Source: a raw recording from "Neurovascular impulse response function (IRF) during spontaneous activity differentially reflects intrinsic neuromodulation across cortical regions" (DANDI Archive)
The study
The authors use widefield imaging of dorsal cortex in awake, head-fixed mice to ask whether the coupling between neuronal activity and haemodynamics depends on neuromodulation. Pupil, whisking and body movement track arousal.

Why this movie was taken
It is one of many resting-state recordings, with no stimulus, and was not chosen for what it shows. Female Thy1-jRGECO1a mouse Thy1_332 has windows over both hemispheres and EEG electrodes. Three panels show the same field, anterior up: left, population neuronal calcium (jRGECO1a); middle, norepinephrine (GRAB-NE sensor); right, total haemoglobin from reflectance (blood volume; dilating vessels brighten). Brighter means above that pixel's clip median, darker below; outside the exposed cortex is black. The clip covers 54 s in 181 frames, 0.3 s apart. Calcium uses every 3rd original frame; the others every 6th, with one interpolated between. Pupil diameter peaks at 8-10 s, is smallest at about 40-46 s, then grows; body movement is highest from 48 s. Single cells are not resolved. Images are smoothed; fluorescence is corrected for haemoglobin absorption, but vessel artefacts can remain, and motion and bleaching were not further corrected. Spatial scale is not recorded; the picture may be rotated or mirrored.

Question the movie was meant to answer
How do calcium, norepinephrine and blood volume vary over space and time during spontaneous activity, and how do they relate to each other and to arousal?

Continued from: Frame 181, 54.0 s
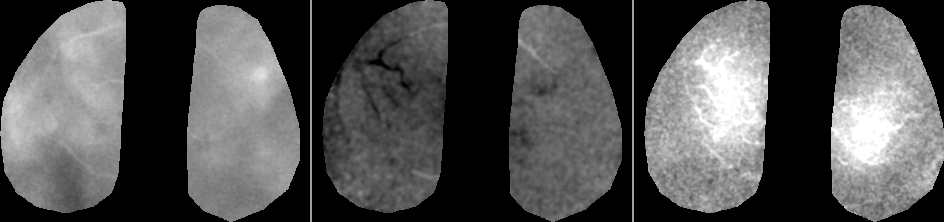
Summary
Cortical excitatory neurons fire in shifting regional patterns. Their activity can dilate nearby arterioles, while shared vascular drives and probably norepinephrine also set blood volume. Here, jRGECO1a calcium alternated between lateral, anterolateral, medial and posterior cortex within fractions of a second to seconds. Matching regions on the two sides usually moved together, but the hemispheres sometimes diverged (12.3, 42.0 s).

Total haemoglobin had two parts. Swings shared by the whole cortex did not follow average calcium, and some rose before neurons recovered (4.8 s). On top of them, from the start of the clip, the pattern of blood across the cortex followed the pattern of calcium by about 0.9 s. This imprint was largest after sustained or repeated firing: laterally at 16.8-18.6 and 36-37 s, and medially at 49-50 and 53-54 s. During late movement calcium stayed 4% or more above median from about 49 to 53 s, medial branches and tissue filled, and blood outlasted the second surge.

GRAB-NE was mostly diffuse. Its slow level was raised for the first 12 s, low from about 13 to 20 s, and highest at 50-53 s; faster swings often opposed blood volume.

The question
This movie answers the question partly. Calcium is regional and fast, norepinephrine mostly diffuse, and blood volume combines global swings with local responses. Local coupling is consistent: once the cortex-wide average is removed, blood correlates with calcium 0.9 s earlier (about 0.5), and one response shape from the first 43 s predicts the later pattern well, so this clip gives no sign that local coupling changed with arousal. Averaged over seconds, GRAB-NE loosely follows arousal, high with the larger pupil early, low as it shrinks and high again as it grows, but bleaching and a few slow cycles limit this. GRAB-NE and blood oppose each other most strongly within the same 0.6 s sample, so the order expected of constriction is not shown; at 37.8-38.4 s blood collapsed before GRAB-NE rose. In one mouse with a sensor mutated not to respond to norepinephrine, larger blood swings moved the fluorescence about ten times less per unit of blood. Residual absorption is thus unlikely to explain the whole diffuse opposition, although it or motion clearly marks vessels. One clip cannot show that norepinephrine changed the coupling.

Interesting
1. Similar neuronal bursts gave unequal blood responses on the two sides: one lateral region gained about 2 uM at 17 and 37 s, the other about half, and at 45.6 s again only the first clearly responded. Vessel supply, window quality or brain curvature may differ. I am fairly sure of the asymmetry, unsure of its cause. Whisker stimulation on each side, with two-photon imaging of arteriole diameter, would separate these. The small response after 44.7 s mainly reflects how brief that burst was.

2. Paired regions sometimes uncoupled: at 12.3 s lateral neurons were about 3% below median in one hemisphere and 3% above in the other, for about half a second. Local sleep-like silence or one-sided sensorimotor drive could cause this. The divergence is clear, its cause a guess. Laminar recordings on both sides, whisker video and callosal silencing would test it.

3. GRAB-NE fell by about 3% within 0.6 s at 4.2-4.8 and 52.8-53.4 s as blood refilled, faster than the seconds-long decay of this sensor type after evoked release in slices (PMC10272411). Norepinephrine could be mixed with motion, or with breathing aliased by sparse sampling. I am fairly sure the falls exist, unsure what they are. Faster imaging with respiration and heart-rate recording, the mutant sensor in similar mice, and adrenergic blockade would distinguish these.

